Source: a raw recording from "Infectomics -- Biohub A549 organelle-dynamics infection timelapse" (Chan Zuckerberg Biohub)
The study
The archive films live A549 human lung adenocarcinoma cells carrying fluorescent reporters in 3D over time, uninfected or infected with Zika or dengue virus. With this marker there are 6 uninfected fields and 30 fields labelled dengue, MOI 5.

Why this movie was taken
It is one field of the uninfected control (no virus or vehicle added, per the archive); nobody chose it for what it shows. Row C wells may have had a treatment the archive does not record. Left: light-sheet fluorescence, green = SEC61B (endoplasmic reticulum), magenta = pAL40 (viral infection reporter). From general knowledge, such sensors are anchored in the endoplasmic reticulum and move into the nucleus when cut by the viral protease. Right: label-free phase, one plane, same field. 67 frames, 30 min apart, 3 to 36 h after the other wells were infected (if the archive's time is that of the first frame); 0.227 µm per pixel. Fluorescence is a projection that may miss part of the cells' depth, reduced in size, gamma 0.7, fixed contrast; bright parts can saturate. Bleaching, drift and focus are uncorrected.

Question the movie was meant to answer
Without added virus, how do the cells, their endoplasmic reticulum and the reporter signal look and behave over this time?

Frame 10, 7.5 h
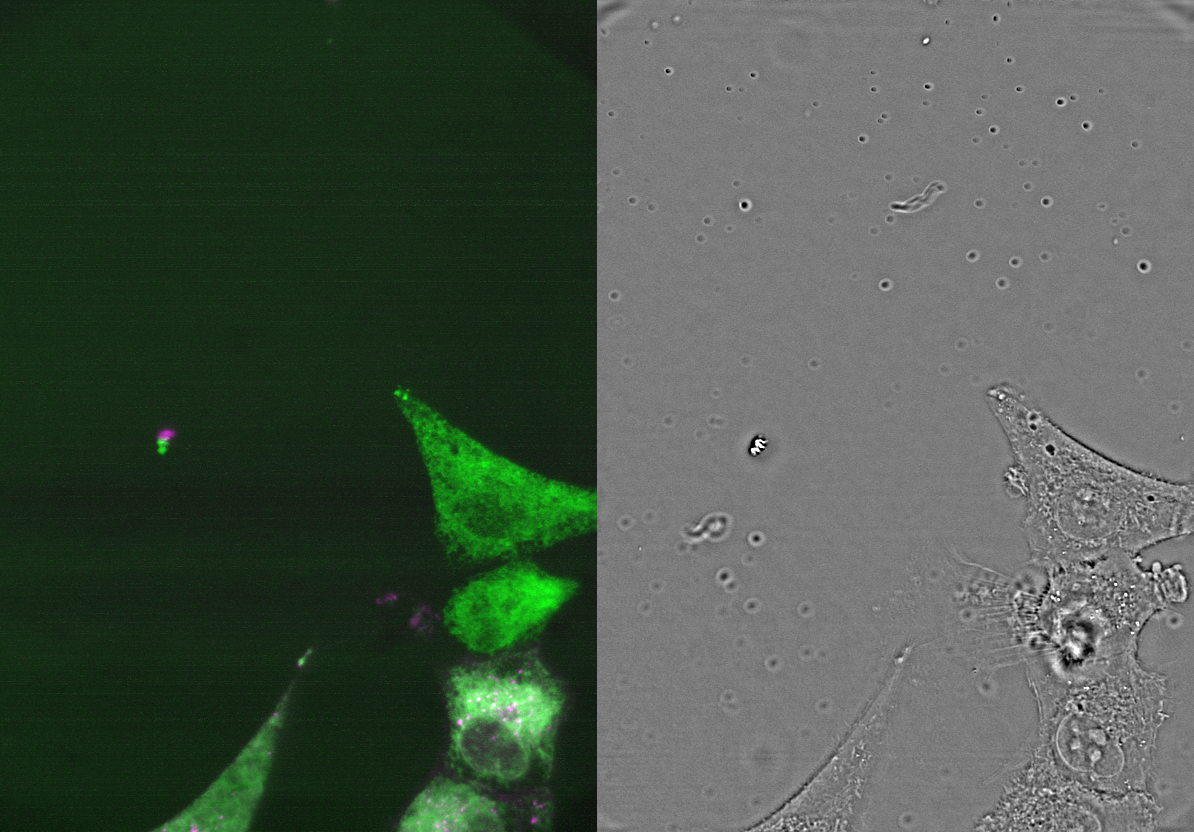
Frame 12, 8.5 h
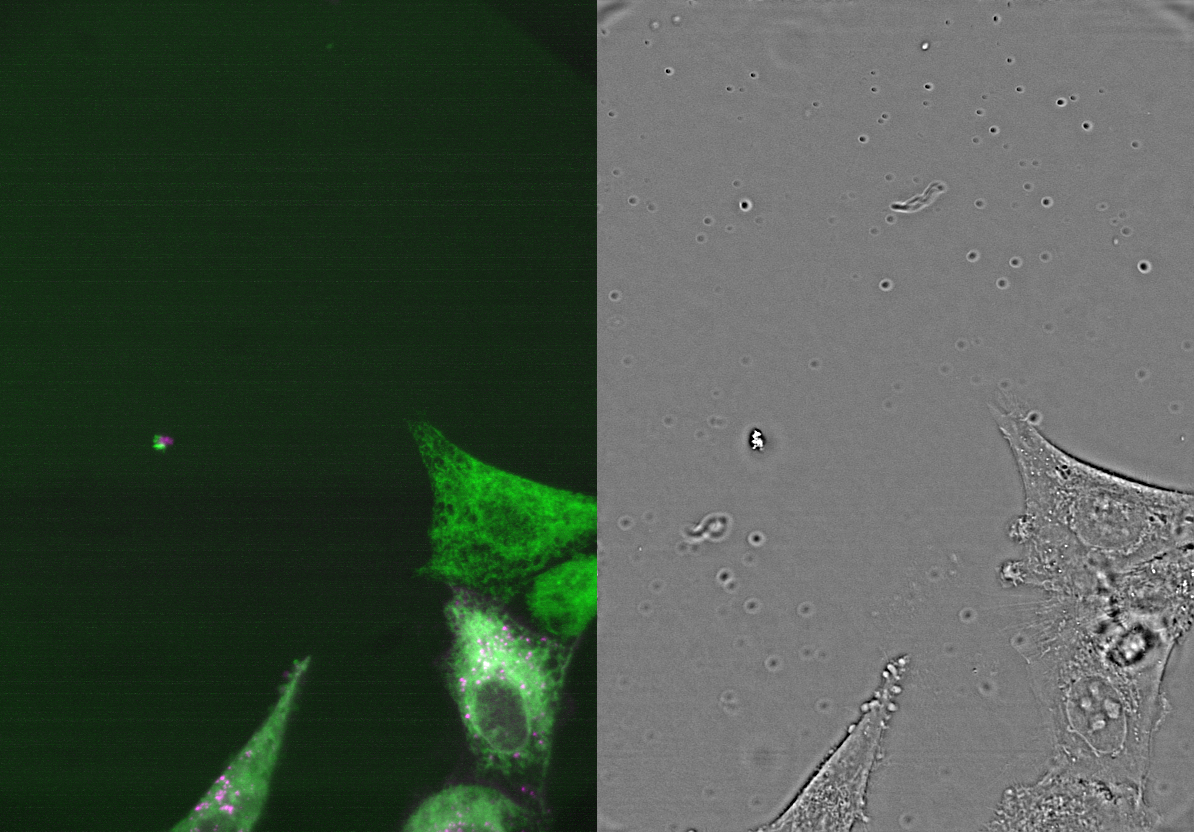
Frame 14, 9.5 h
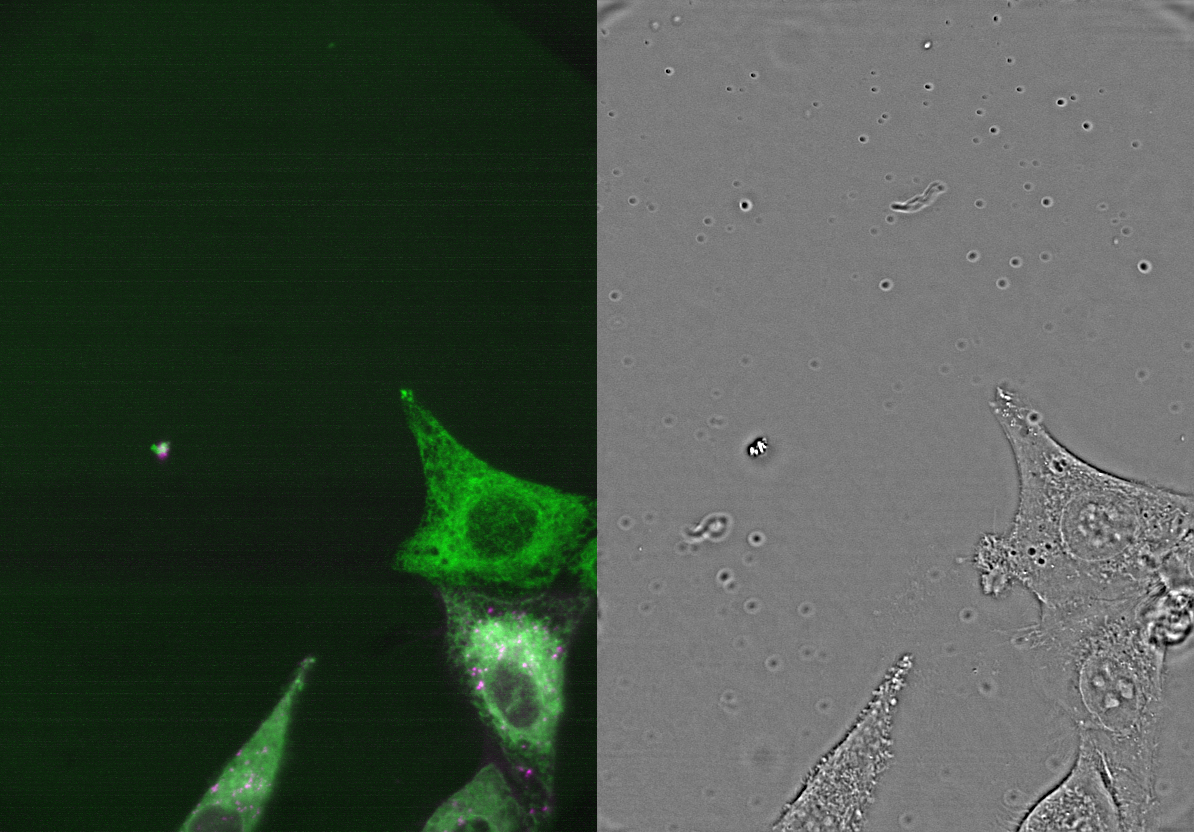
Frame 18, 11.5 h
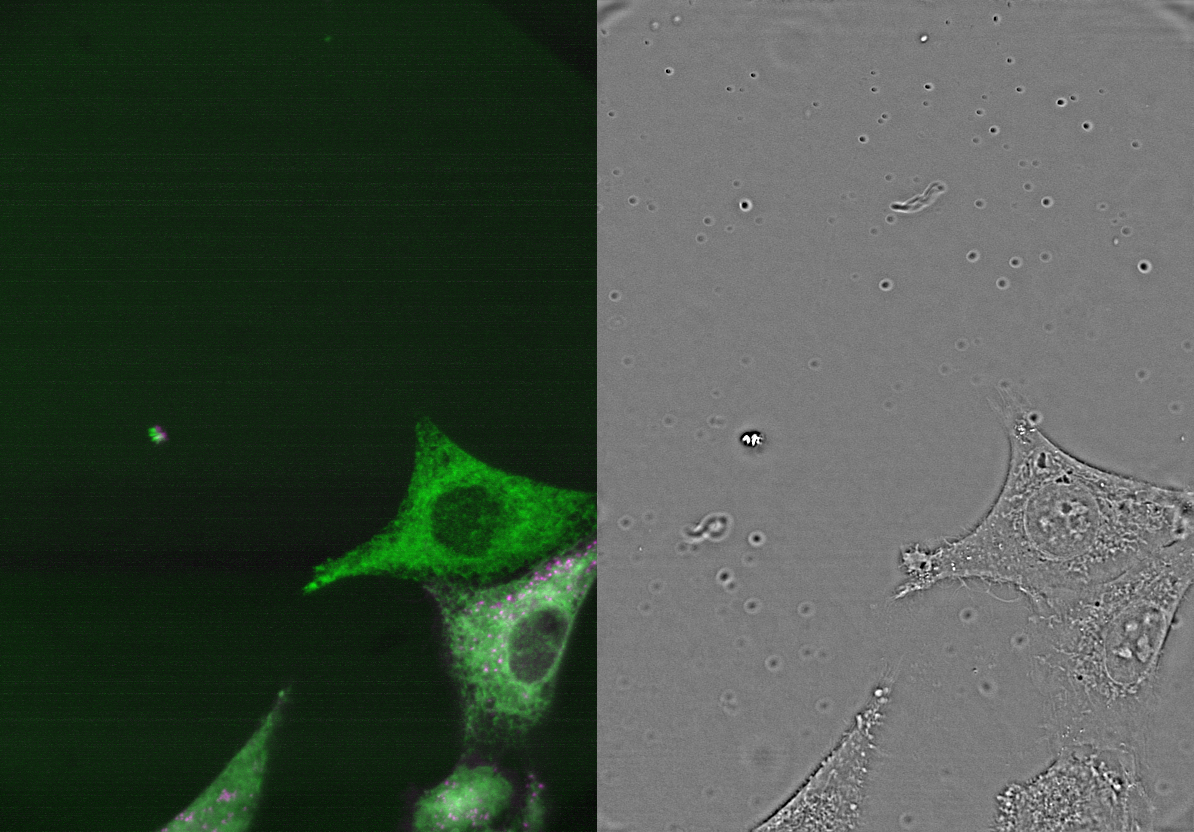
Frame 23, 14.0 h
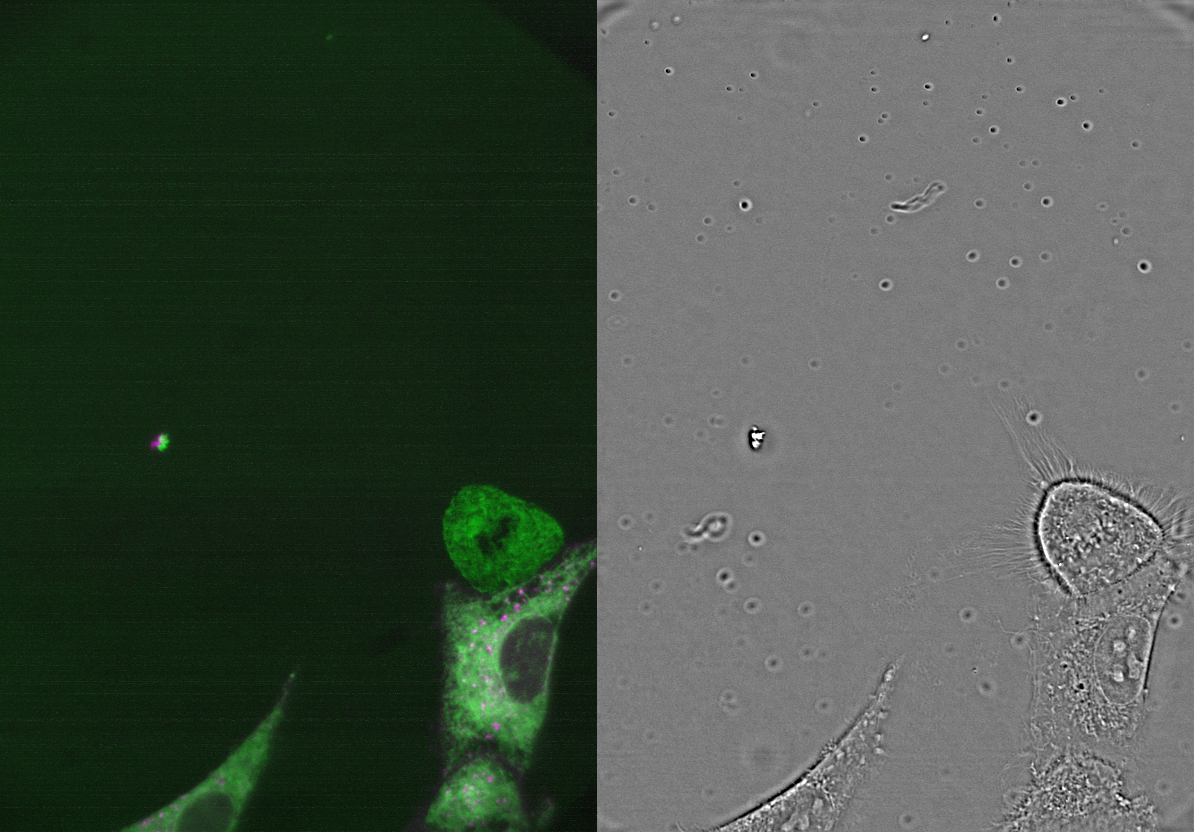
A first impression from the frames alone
One daughter rebuilds the mother's whole outline on the same anchor sites and holds it for about 20 h. Seen: before rounding, the mother has an upper arm and a long lower arm. The daughter regrows both by 16-17 h. Its lower tip returns to the mother's 13 h tip position and stays there to 36 h. Its upper tip goes beyond the mother's 13 h position, back to the point she held at 7.5-9.5 h and had already given up. From about 26.5 h, when the sister is no longer distinguishable beside it, SEC61B also extends toward the mother's third corner. Known: retraction fibres can guide respreading (PMC7614879). Inference: some adhesion or matrix memory may outlast the immediate premitotic shape, and one daughter can take nearly all of it. This extends the earlier note, which stressed only the upper arm. Attraction to free space or chance is possible with a single clear lineage.

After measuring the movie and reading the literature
Daughter cell returns to its mother's foothold sites
After one lung cancer cell rounded up and divided, one daughter spread back to both of her mother's old footholds, and thin fibres still led to one that the mother's cell body had left about 4.5 hours before rounding.

What failed first. The daughter does not demonstrably rebuild the mother's whole outline: overlap exceeds the 95th percentile of a rotated/mirrored null only modestly at 24.5-28.5 h, and is at or below it at 15-17 h and 30.5-36 h, because the lower right flank is missing. She does not hold both tips for 20 h: the upper one withdraws at about 20-29 h and returns. The third corner lies at the field edge. No fibre cutting, adhesion marker or random-point tip test could support cause.

What holds, in the 1 tracked lineage, is a return to two maternal tip sites. The mother rounds at 14.0 h. By 16.5 h the daughter's lower arm reaches her mother's tip and stays a median 1.7 um from it (maximum 13.6). By 15 h the upper arm is about 2 um from where the mother's tip had been at 6-9.5 h, and 11 um beyond her last edge. Phase shows why this is not mysterious: when the mother drew back she left a fan of fibres towards the old site, visible in frames 11-22 and on the rounded cell in frame 23, and the daughter lies along that track in frame 24. Later she withdraws and refills the same arm in interphase.

Other divisions, all in well C2, agree on return: 3 of 3 judged by eye, unblinded and chosen for clarity, so 4 of 4 in all. In none of those three did one daughter keep nearly everything, and in field 0006 one daughter soon moved on. The stronger statement, return past the premitotic edge, stands at 1 of 2: in field 0001 an older, farther site was not regained. Lasting occupation is not clearly special, since one undivided neighbour is about as static, though two other undivided cells drifted more. The dengue field was too crowded to test.

Could the data format produce it? Drift is about 1 px at most. The fluorescence projection and fixed contrast can hide the thin arm and explain some lower-tip jumps, but single-plane phase shows the same tips and fibres. The 30 min sampling hides the path between frames 23 and 24, and cropping hides the right-hand side. Movies were read frame by frame, not averaged.

Retraction-fibre-guided return to the maternal footprint is in print (PMC7614879); matrix footprints that attract cells are known too (PMC8257581) and cannot be excluded. What remains is one case in which fibres from an interphase retreat carried through mitosis. Seen: positions, fibres, timing. Untested: guidance by them. The archive has no paper. An attractive but ordinary example, claimed only for these cells of one well, which may have had an unrecorded treatment.

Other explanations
1. Deposited matrix/adhesion footprint outlasting fibres: possible contributor, about 25%, not separable here. For: footprints attract cells (PMC8257581). Against: visible fibres suffice; in field 0001 a farther site (tip about y 430 at frames 3-4, fibres at frame 5) was not regained, daughters stopping near y 355-375, about where the clear fibres of the round cell ended (about 360; one faint strand seemed to go further).
2. Attraction to free space: about 10% as main cause. For: both arms point into open space. Against: much open edge, yet both tips fall within about 2 um of old sites.
3. Chance: under 10% for both tips, a judgement without a formal tip null. For the whole outline, chance-level similarity is not excluded (IoU).
4. Drift, display or segmentation artefact: about 2% for the tips (phase agrees).
5. Unrecorded row C treatment lowering motility: cannot be excluded; all scored divisions are in well C2.

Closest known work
NEAREST: PMC7614879 (opened, passages): MCF10A; daughters respread along retraction fibres to re-occupy the mother's footprint; fibres are a memory of interphase shape; mother-daughter similarity by Jaccard index; Ras breaks fibres, impairs this and makes respreading asymmetric. Same: return to the maternal footprint along fibres. Left as new: only that a daughter reached a site the mother's edge had already left before mitosis (1 of 2 testable cases), and hours-long follow-up.
PMC8257581 (opened, passages): migrating cells leave long-lived footprints that attract cells. Differs: migration on patterned substrates, not division.
PMC7619237 (opened, passages): interphase shape sets division mode and asymmetry. Differs: elongated cells that do not round up.
PMC9106588, PMC10104879, PMC7521479 (abstract openings only): mitotic adhesion and retraction-fibre memory for the spindle.

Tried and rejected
Drift as cause. First segmentation clipped the upper tip at y 380 and lost the dim lower arm; replaced in a check. Whole-outline match against a rotation/mirror null: mixed, mostly at or below its 95th percentile. Special 20 h holding: one of three undivided control cells was about as static, two were less so. Row D test failed because of crowding. Searches for persistent mitotic adhesions and the Ras/HeLa motility study cited in PMC7614879 gave no closer paper; title/abstract search only.

